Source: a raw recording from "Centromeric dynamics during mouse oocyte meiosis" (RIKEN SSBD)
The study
Confocal time-lapses of mouse oocytes in meiosis, covering SUMO, PIAS ligases, Sgo2 and PP2A at centromeres, and centromeric cohesion. Rec8 is the meiotic cohesin subunit that the protease separase can cut.

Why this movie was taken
It is one of several recordings of oocytes expressing a two-tag fusion at kinetochores, with either a cleavable (Rec8f) or a non-cleavable (Rec8f(nc), "mut") Rec8 fragment between the tags. This one is non-cleavable, mEGFP-Rec8f(nc)-mCherry-CENP-C, presumably the control for the cleavable version; that purpose is inferred from the names. Left: fluorescence, mEGFP green and mCherry magenta (overlap looks white), probably both on the fusion; the archive's colour key is unreliable. It is a maximum projection of 5 planes 3.9 µm apart, so objects between or outside planes can be missed. Right: transmitted light, middle plane. 0.138 µm per pixel, field 35 µm; 270 frames about 2.01 min apart, 0 to 539.9 min; one frame is missing (black). The starting stage is not recorded and no treatment is stated. Smoothed, gamma 0.8, fixed contrast per channel, bleaching uncorrected. Whole-field jumps are probably re-centring.

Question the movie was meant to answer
How do the two tags at kinetochores compare in position and brightness over time when the Rec8 fragment joining them is non-cleavable?

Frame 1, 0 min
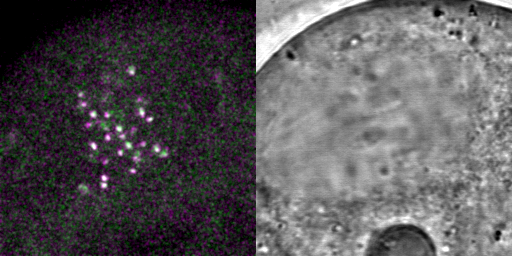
This is a mouse oocyte in meiosis, where each bivalent, a pair of homologous chromosomes, is held together by crossovers and by Rec8 cohesin along the chromosome arms. At anaphase I, separase cuts arm Rec8 so that homologs part, while Sgo2–PP2A keeps centromeric Rec8 dephosphorylated and resistant to cutting. The probe places a Rec8 fragment at kinetochores through CENP-C. If separase cut a cleavable fragment, mEGFP would be released while mCherry stayed with CENP-C. Here the fragment cannot be cut, so both tags should stay together through anaphase, and any loss of mEGFP alone would need another cause, such as bleaching.

The oocyte has probably already broken down its nuclear envelope and built a spindle: no nuclear outline is visible, and a smooth, faintly streaked zone near the cortex excludes the granular cytoplasm. Within it, more than twenty kinetochores spread over roughly 12 by 16 µm, some in close pairs, without two separated sets. This fits prometaphase or metaphase I, before homologs part, though the frame alone cannot exclude meiosis II. Most kinetochores carry both tags, with varying ratios. The large dark sphere lies in granular cytoplasm away from them, so it is probably an oil droplet from injection rather than a nucleolus.

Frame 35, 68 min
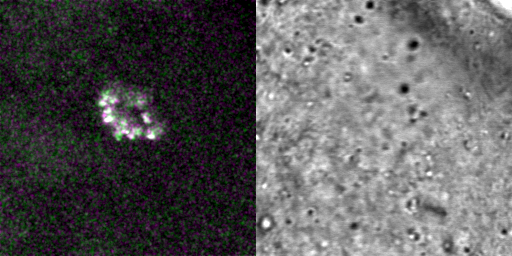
The oocyte goes through anaphase I: separase has evidently opened arm cohesion, and the spindle pulls homologs apart. Through 46 min about 30 kinetochores only jostle in one group. A gap opens by 48 min, and at 50 min two sets of roughly 13 and 17 resolved kinetochores lie about 16 µm apart, then about 22 µm at 52 min. Each should hold 20 fused sister pairs, so a few are probably missed between planes. At 52 min the cortex between the sets is sharply notched, as a cleavage furrow starting polar body formation would be.

From 54 min the view re-centres on one set, probably the one kept in the oocyte because the oil droplet lies in its cytoplasm, and the partner leaves the field. The followed set shrinks from about 11 by 9 to 9 by 6 µm and forms a ring by 68 min, as centromeres bunched around a spindle pole would. The clear spindle zone fades from the granular cytoplasm.

Both tags stay on both separating sets and their ratio holds within about 15%. Separase sensors placed on chromosomes report its activity in oocytes by losing one colour at anaphase I (PMC12436617), and two oocytes with the cleavable fragment lost about half their mEGFP relative to mCherry at this step. The uncleavable linker therefore resists active separase here.

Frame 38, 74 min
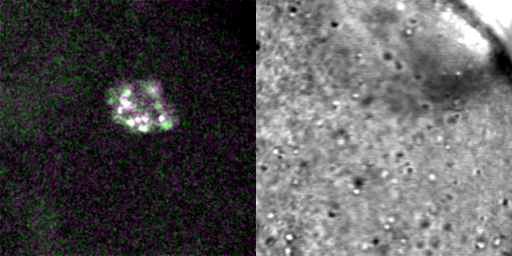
The oocyte keeps its followed chromosome set compact after anaphase I while the nearby cortex changes in a way that fits polar body extrusion. In mouse oocytes, the anaphase spindle signals RhoA and actomyosin to constrict the cortex around its outer half. Here a shaded band forms beneath the surface by 70 min, and by 74 min it meets the oocyte edge at a dense, sharp crease, as the junction between oocyte and budding polar body would. The edge also comes a few micrometres nearer the kinetochores, but the whole view shifts too, so this does not measure cortical movement.

The kinetochore ring keeps its size, about 10 by 6–7 µm, with its centre open at 70 min and partly filled with spots by 74 min. The set is probably tilting or compacting at its spindle pole. The partner set is outside the field.

Both tags stay together on the cluster at an unchanged ratio, as expected if separase cannot cut the linker.

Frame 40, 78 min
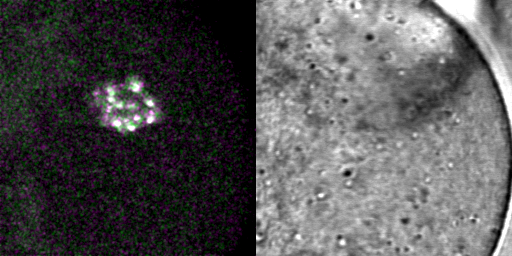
The oocyte is probably in late anaphase or telophase I, about half an hour after its homologs parted, with the followed kinetochore group tightening slightly. Over 4 min the kinetochores close from about 9.5 by 7 to 8.5 by 7 µm and resolve into a rounder ring of distinct spots with a few inside. Spindle fibres may be focusing the set toward its pole, or it may be tilting.

The visible cortex is a smooth convex curve about 15 µm from the kinetochores, with no notch. The shaded band now reaches a few micrometres farther inward, close to the kinetochores, and separates granular cytoplasm from a finer-textured region. It is probably the edge of the polar body or its furrow lying above or below focus, although a defocused surface contour could look similar.

Both tags remain on the same kinetochores, with no selective loss of mEGFP.

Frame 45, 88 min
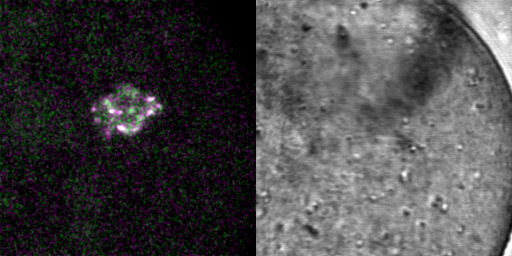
The oocyte shows no clear new step in division, and its followed kinetochore group holds a compact ring for these 10 min. The ring stays near 9 by 6–7 µm while individual kinetochores rearrange and fade in and out of the sampled planes from frame to frame. The remnant of the anaphase I spindle probably keeps the centromeres bunched; mouse oocytes go from meiosis I to II without re-forming a nucleus, and no nuclear outline appears.

The shaded band persists and its outer boundary becomes more defined, from about 82 min, with its inner end overlapping the kinetochores' position. Such persistence fits the contour of a polar body above or below focus, though the visible cortex remains smooth and the focus drifts.

Kinetochores look somewhat dimmer at 88 min, and several are relatively richer in mCherry. Brightness and tag ratio fluctuate between neighbouring frames without a sustained loss of mEGFP, so focus explains this better than cutting of the linker.

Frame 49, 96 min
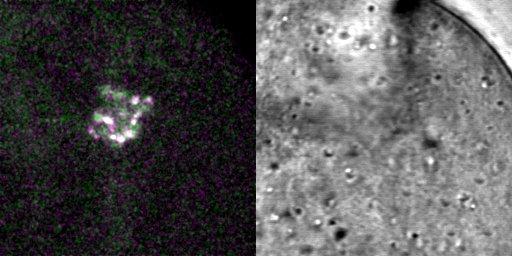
The oocyte's followed chromosome set begins to loosen and change shape. At 92 min small kinetochore groups stand apart from the main cluster on its cortex-facing side, and by 96 min the ring is an uneven horseshoe, still about 9 by 8 µm. About 45 min after the homologs parted, this may be early rearrangement as the meiosis II spindle assembles, since mouse oocytes do not re-form a nucleus between divisions. Tilting of the set could look similar. The groups do not move away as a second set, so this is not another segregation.

The shaded band fades and swings to a steeper angle, while its outer end becomes a dense dark patch at the cortex. This strengthens the case for a polar body junction entering the sampled view, though focus drift contributes and no whole polar body is resolved.

mEGFP and mCherry are both strong on many kinetochores. The summed signal of this one set now exceeds that of the whole undivided group before anaphase, in both tags alike. Crowding into focus may contribute, but more of the fusion may also be loading onto CENP-C sites. The linker remains intact.

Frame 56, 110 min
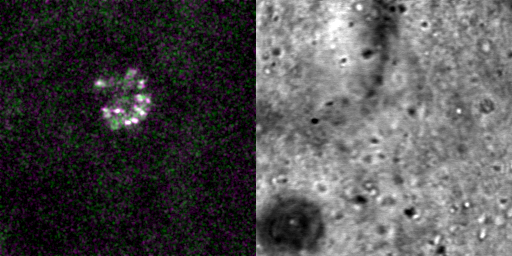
The oocyte's followed chromosome set stays together, with no sign of a second segregation. From 100 min a sparse row of kinetochores on its cortex-facing side partly separates from a denser arc. The gap opens and narrows between frames, and the row stays within about 3 µm, so the set remains 8–9 µm across. Probably the chromosomes are being re-sorted as meiosis II spindle fibres form, or the set is tilting.

The shaded band now bends into a rounded contour, clearest from 100 to 106 min, beneath a brighter region that overlaps the kinetochores. A curved outline fits a polar body lying above or below focus, which would hold the partner set, better than a straight fold would. Spindle-cleared cytoplasm or defocus could look similar, and no separate polar body is resolved.

The oil droplet reappears mainly because the view shifts; it stays roughly 21–23 µm from the kinetochores. Both tags begin to fall together, the summed signal dropping by about a quarter to a third between 98 and 110 min with the ratio unchanged. That is not loss of mEGFP alone, so the linker is still intact.

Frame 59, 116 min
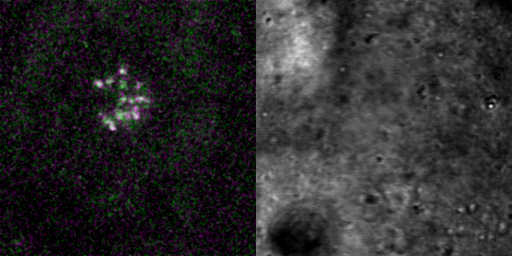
The oocyte keeps its single kinetochore group together but lets the order within it loosen, probably as chromosomes re-orient on a forming meiosis II spindle. The gap between the cortex-facing row and the denser arc partly closes at 112 min, joining them into a horseshoe. By 116 min the arc has broken into short irregular rows, some across the former hollow. The group stays about 8–9 µm wide, so this is rearrangement or tilting rather than segregation.

The rounded bright region and its dark border persist, but by 116 min the border has shifted so that the kinetochores lie mostly outside the region, beside its inner edge. This arrangement would suit chromosomes retained in the oocyte next to a polar body. However, the oil droplet blurs and the whole transmitted view darkens together, so changed focus or illumination could explain much of the shift.

Both tags continue to fall together: the summed signal drops by about 40% between 110 and 116 min while their ratio stays near its starting value. Focus may add to this, but a shared decline fits less fusion on each kinetochore, not cutting of the linker.

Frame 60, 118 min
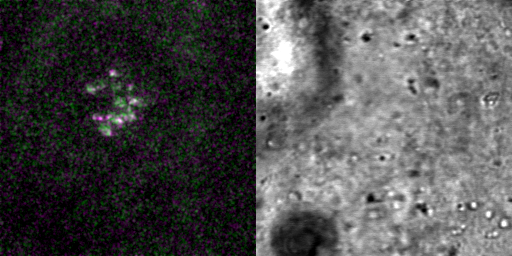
The oocyte keeps its one visible kinetochore group intact, with only local reshuffling that suggests chromosomes still being positioned on spindle fibres. The group stays about 8–9 µm tall; the kinetochores farthest from the cortex-facing row form a more continuous short row, but no second set separates. The group also sits roughly 1 µm nearer the rounded region relative to nearby granules, too small a step to call directed movement.

With transmitted contrast restored, the rounded bright region still has a dark border, and the kinetochores lie just outside it in finer-textured cytoplasm with few granules. The arrangement suspected at 116 min is therefore not just a product of that frame's dimness. It fits chromosomes kept in the oocyte on a spindle beside a polar body, although a defocused contour remains possible and no polar body is resolved.

Both tags remain on the group. A few kinetochores look mCherry-rich beside others keeping strong mEGFP, so this resembles earlier fluctuations rather than linker cleavage.

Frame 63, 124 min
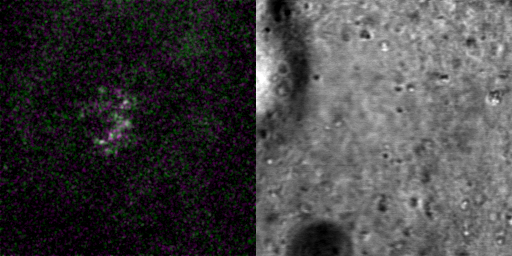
The oocyte keeps its single kinetochore group together in a cleared zone of cytoplasm, as expected if a spindle is holding chromosomes there. The kinetochores form a broken C, open toward the rounded bright region, and individual ones reshuffle over 6 min. The group stays about 8–9 µm long and no second set appears, so this is not segregation.

The dark border steepens and by 124 min lies about 4 µm farther from the kinetochores, leaving them well inside smooth cytoplasm with few granules. Small vesicles show on its far side, so the bright region probably contains cytoplasm, as a polar body would. A polar body junction narrowing or tilting could draw the border away, but the granules in focus also change, so a new focal plane may explain it. No complete polar body is resolved.

Both tags weaken together, the summed signal falling by a further third or more between 118 and 124 min. The sharp step at 124 min may partly be focus, but it continues a decline running since about 100 min, as if the fusion is leaving kinetochores or each spot now carries less. Cutting the linker would remove mEGFP alone, and the ratio does not change.

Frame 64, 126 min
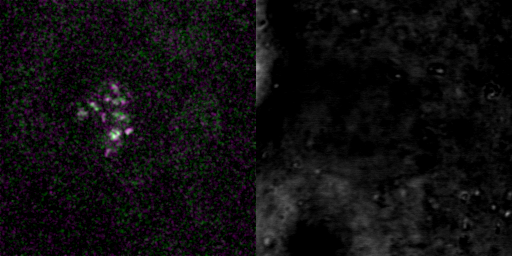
The oocyte keeps its one visible kinetochore group together through these 2 min, with no second set and no sign of a new segregation step. The group still spans about 9–10 µm, but its broken C is now a looser set of spots and short rows. A few kinetochores lie on the side facing the rounded region, partly occupying the C's opening. Chromosomes shifting on spindle fibres could do this, but so could a different set of kinetochores falling within the sampled planes.

Both tags brighten only slightly on individual kinetochores, and the group as a whole stays at its new low level. The weakening of the past 20 min is therefore not just one badly focused frame. One kinetochore is mCherry-rich beside a neighbour strong in mEGFP, within earlier fluctuation, so nothing points to linker cleavage.

The cytoplasm has not changed in any way that can be read biologically: transmitted light drops sharply and several granules turn from dark to bright, as a focus shift would cause. The apparent further retreat of the border therefore says nothing new about a polar body.

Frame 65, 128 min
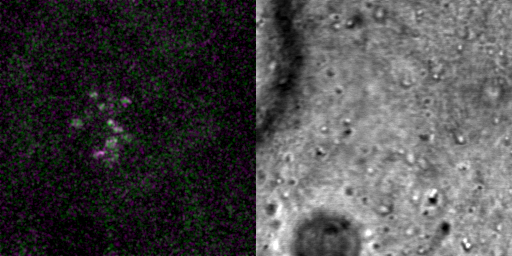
The oocyte still holds its kinetochores as one group, with no second set and no sign of segregation. The group keeps a span of about 9–10 µm, but fewer kinetochores are resolved and they form a looser scatter, with a few spots on the side facing the dark border and a short chain opposite. Chromosomes jostling on spindle fibres could produce this, though some kinetochores may also have left the sampled planes.

With transmitted contrast restored, the kinetochores again lie in finer-textured cytoplasm with relatively few large granules, as a spindle region would. The dark border is clear again, about 7 µm from the nearest kinetochores, with vesicles on its far side. Its persistence through the focus change favours a real fold or cell boundary, such as a polar body junction, but no complete polar body is resolved.

mEGFP and mCherry stay equally weak, at roughly the level of 124–126 min, with one mCherry-rich spot. A shared low level held over several frames fits less fusion per kinetochore better than a momentary loss of focus, and it is not linker cleavage.

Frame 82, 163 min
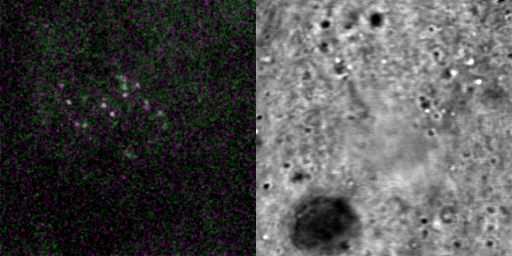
The oocyte is spreading its single kinetochore group across a reappearing spindle-like zone, probably as meiosis II prometaphase microtubules stretch and re-sort the chromosomes. The group lengthens from about 10 to roughly 14 µm or more by 140 min. It briefly forms two clusters about 2–3 µm apart at 145 min, a curved chain at 151 min, and a loose scatter by 163 min. The clusters do not move steadily apart, so this is not segregation. From 140 min smooth cytoplasm, faintly streaked at first, excludes granules around or beside the kinetochores, as spindle fibres would.

Some 90 min after the homologs parted, with no nucleus re-formed, this is the order expected as an oocyte passes straight from meiosis I into meiosis II. The dark border leaves view by 145 min while the oil droplet stays in place, so the presumed polar body is no longer in the sampled field.

Both tags persist on many kinetochores at a steady low level, with mixed ratios from spot to spot. No selective mEGFP loss is evident long after separase acted, so the linker has survived anaphase I.

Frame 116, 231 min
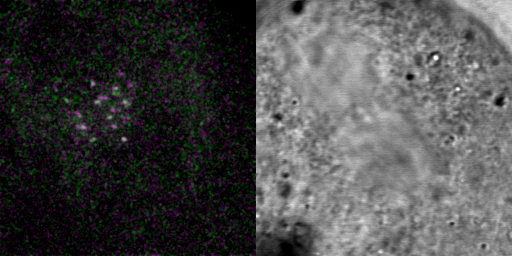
The oocyte is probably gathering its chromosomes toward the middle of an elongated bipolar meiosis II spindle, with no sign of anaphase II. The kinetochore group shrinks from about 14 µm across to roughly 9–10 µm by 209 min, then stays near that size with brief wider frames, so the spreading seen at 163 min was temporary. By 185–197 min a faintly streaked, granule-poor zone roughly 25 µm long surrounds the kinetochores, as microtubules excluding organelles would. By 231 min two smooth lobes flank a bumpier strip that overlaps part of the group. This would suit two half-spindles with chromosomes between them, although a changed focal plane could also divide the zone.

The slow gathering of a scattered set into the spindle middle is congression, here probably of dyads whose sister kinetochores are finding opposite poles. The cortex re-enters view as the field shifts, smooth and unfurrowed.

mEGFP and mCherry still mark the same group at a steady level. Several kinetochores are mCherry-rich, but others keep both tags, so linker cleavage is not indicated.

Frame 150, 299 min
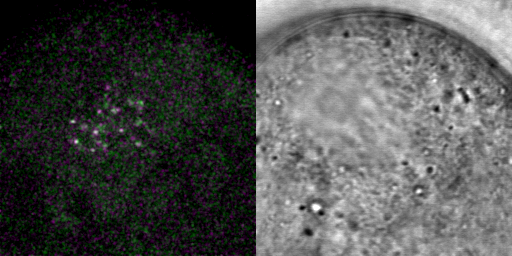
The oocyte is still aligning chromosomes on its meiosis II spindle, which now lies nearer the visible cortex. The field keeps the kinetochores roughly centred, but the cortex draws about 4 µm nearer to them, from about 21 to 17 µm, and the oil droplet recedes out of view on the opposite side. Opposite changes at two landmarks suggest the spindle shifts relative to the cytoplasm; actin keeps meiosis II spindles close to the cortex in mouse oocytes, although rolling of the oocyte or focus drift may contribute. The granule-poor zone leads toward the smooth, unfurrowed cortex, with kinetochores in its deeper half. The second lobe seen at 231 min is lost by 243 min, so the two-half-spindle picture is less secure; a tilted spindle could explain it.

The main kinetochore group stays 9–10 µm across. From 245 to about 283 min one or two kinetochores sit about 8–9 µm from its centre, on the side away from the cortex, probably a chromosome near a pole that has not yet congressed. No second set forms.

Tag ratios swing both ways around their starting value and the overall brightness is steady, so nothing indicates linker cleavage.

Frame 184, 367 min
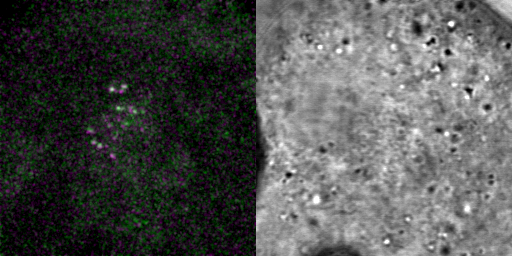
The oocyte is probably arranging its chromosomes into a metaphase II plate, with no anaphase yet. By 311 min the rounded kinetochore group is becoming an oblique band about 10 µm long, 5–7 µm wide by 329–343 min, and keeps roughly that shape to 355 min. The band lies across the faintly streaked, granule-poor zone, as a plate lies across its spindle. It is much narrower than the 12 µm or more spanned before anaphase I, which suits dyads with closely spaced sister kinetochores facing opposite poles, though tilt also sets the apparent width.

At 327–343 min one or two kinetochores again sit about 6–8 µm from the group's centre on the side away from the cortex, probably a late chromosome near a pole. By 367 min the band breaks into a trio, a central group and a short row. These spread mainly along the band, so they are not two departing sets. A loosening or tilting plate, or kinetochores missed between planes, could explain it.

The approach to the cortex seen by 299 min is not sustained: the cortex recedes by about 3–6 µm and the oil droplet returns. Spindle drift, oocyte rolling or refocusing could do this.

Both tags persist at a steady level, with ratios varying both ways.

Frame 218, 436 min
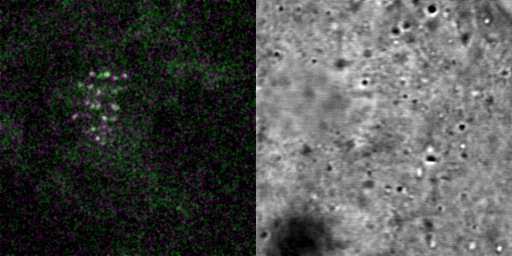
The oocyte is probably at or close to metaphase II, holding its chromosomes near the spindle middle without starting anaphase. The loosened group of 367 min gathers again by 389 min into a band about 9–10 µm long and 5–6 µm wide, then varies in width to about 7–8 µm, so that loosening was temporary. By 436 min several short rows run across the band. Sister kinetochores pulled toward opposite poles could line up this way, though overlap in the projection could do the same.

Between about 387 and 417 min isolated spots carrying the tags recur on one or both sides of the group, roughly 7–9 µm away on one side and 8–12 µm on the other, along the inferred spindle axis. They are probably kinetochores of chromosomes near the poles, seen intermittently as they pass between planes, and no second set forms.

The granule-poor zone is especially clear at 389–413 min, and the kinetochores overlap its darker, bumpier inner part, consistent with chromosomes on spindle fibres.

Kinetochores look mCherry-rich at 423 min, but strong mEGFP is back by 436 min. The linker has stayed whole since anaphase I.

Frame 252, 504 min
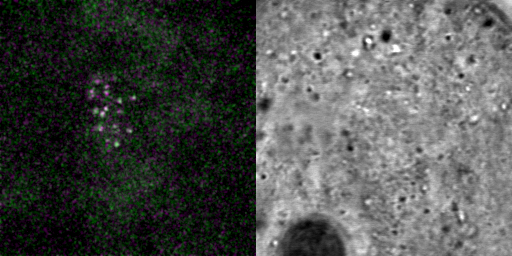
The oocyte still holds its chromosomes in one metaphase-like group and has not started anaphase II. More than seven hours after its homologs parted, this stability fits the natural arrest at metaphase II, where Emi2 inhibits the APC/C until fertilization (PMC9656630). The kinetochore group remains about 9 µm long. It narrows from about 7 to 4–5 µm at 458 min, then widens to 6–7 µm by 470 min, without splitting into departing sets. The short rows of 436 min become a scatter, so that order was temporary or depended on tilt.

A spot carrying both tags recurs near one end of the inferred spindle axis: about 10–11 µm away at 454–458 min, 5 µm at 462 min, 8 µm at 476–480 min and again around 500–506 min. The recurrence fits a chromosome that has not settled on the plate, passing in and out of the sampled planes.

The spindle is not migrating: the kinetochores stay about 18–20 µm from the oil droplet, beside granule-poor cytoplasm.

Both tags dim together from about 456 to 492 min and partly recover by 504 min, with mixed spot-to-spot ratios, which fits focus rather than bleaching or cleavage.

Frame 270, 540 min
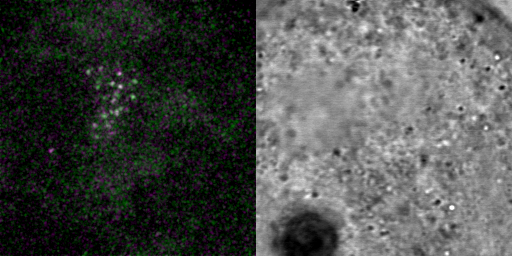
The oocyte ends the recording with its chromosomes still held in one metaphase-like plate and no visible anaphase II, as expected of metaphase II arrest with spindle forces balanced and separase inhibited. The kinetochore group stays about 9 µm long, narrows briefly at 528 min, bends at 534 min, then returns to about 6 µm wide. The granule-poor zone, clear at 516 min and again at 540 min, extends about 20 µm, with the kinetochores lying across its middle, as a plate lies across a bipolar spindle. The distance to the oil droplet barely changes, so the spindle is not migrating.

At 522 and 540 min a spot lies about 8–11 µm from the group, on the same side as the one seen intermittently at 454–506 min. Recurrence there fits a chromosome near a pole, but debris could do the same.

Both tags remain on the group at about the level they have held since about 130 min, with mixed ratios from spot to spot and no net loss of mEGFP. The tags were together before, during and after the segregation of homologs at 48–52 min, so the movie does test the linker against active separase, and the linker held.

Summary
This oocyte completes meiosis I and arrests in what is very probably metaphase II. At 0–46 min about 30 kinetochores lie in one group in a large, granule-poor spindle zone. Homologs part at 48–52 min: two sets move about 16 and then 22 µm apart while the cortex between them furrows. The view then follows one set, probably the oocyte's own because it shares cytoplasm with the oil droplet; the partner leaves the field. A rounded, dark-bordered body beside the followed set from about 70 to 138 min is probably the polar body, though never seen whole.

The followed set contracts to a ring about 9 by 6 µm by 68 min, loosens from about 92 min, and spreads to about 14 µm from 140 min as a granule-poor zone returns. It regathers by about 209 min and forms a narrow plate by 329–343 min that persists to 540 min. No nucleus re-forms, and anaphase II does not occur. A second non-cleavable oocyte showed the same sequence of parting, compact arcs or ring, and regathering.

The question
Answered, with one limit. mEGFP and mCherry share the same kinetochores throughout. In display-scaled signal their mean ratio is about 1 before anaphase, mostly 0.93–1.14 from 48 to 68 min, and scatters around 1 afterwards with no trend. In two oocytes with the cleavable fragment the same ratio fell to about half after anaphase I, then climbed back over roughly an hour, probably as uncut fusion loaded. The non-cleavable linker therefore holds while separase is active. A second non-cleavable oocyte also kept its ratio near 1.

Brightness changes in both tags together. The summed signal of the one followed set rises above that of the whole undivided group by 72–102 min, falls to about a quarter to a third of that by 124–132 min, and then stays roughly level for nearly seven hours, apart from a dip at 456–492 min. Continuous bleaching does not fit that time course. The limit is that these are smoothed, gamma-scaled projections of widely spaced planes, so raw stacks are needed for exact amounts.

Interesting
1. The shared rise and fall of both tags around the meiosis I-to-II transition, also seen in the second non-cleavable oocyte, could mean that the CENP-C fusion loads extra copies while CDK1 activity is low and loses them as the meiosis II spindle forms. Crowding in one focal plane could exaggerate it. Moderate confidence in the change, low in its cause. Test with closely spaced z-stacks, a CENP-A or CREST reference, and mCherry-CENP-C without Rec8.

2. Individual kinetochore spots stay about half as bright after 130 min as before anaphase. Sister kinetochores become individualized in meiosis I (PMC12436617), so each spot may be one sister instead of a fused pair; loss of fusion is an alternative, since the number of resolved spots does not clearly double. Low confidence. Test by resolving sister pairs in metaphase II with dense z-sampling.

3. One or two tagged spots recur about 5–12 µm from the plate, on one side at 245–283 and 327–343 min, on both sides around 387–417 min, and near one pole to 540 min. They could be chromosomes or single chromatids that fail to settle, perhaps from weak attachment or lost cohesion, or debris in some frames. Moderate confidence that they are kinetochores, low in the cause. Test with DNA and centromere staining, chromosome spreads, and uninjected controls to check whether the probe disturbs alignment.

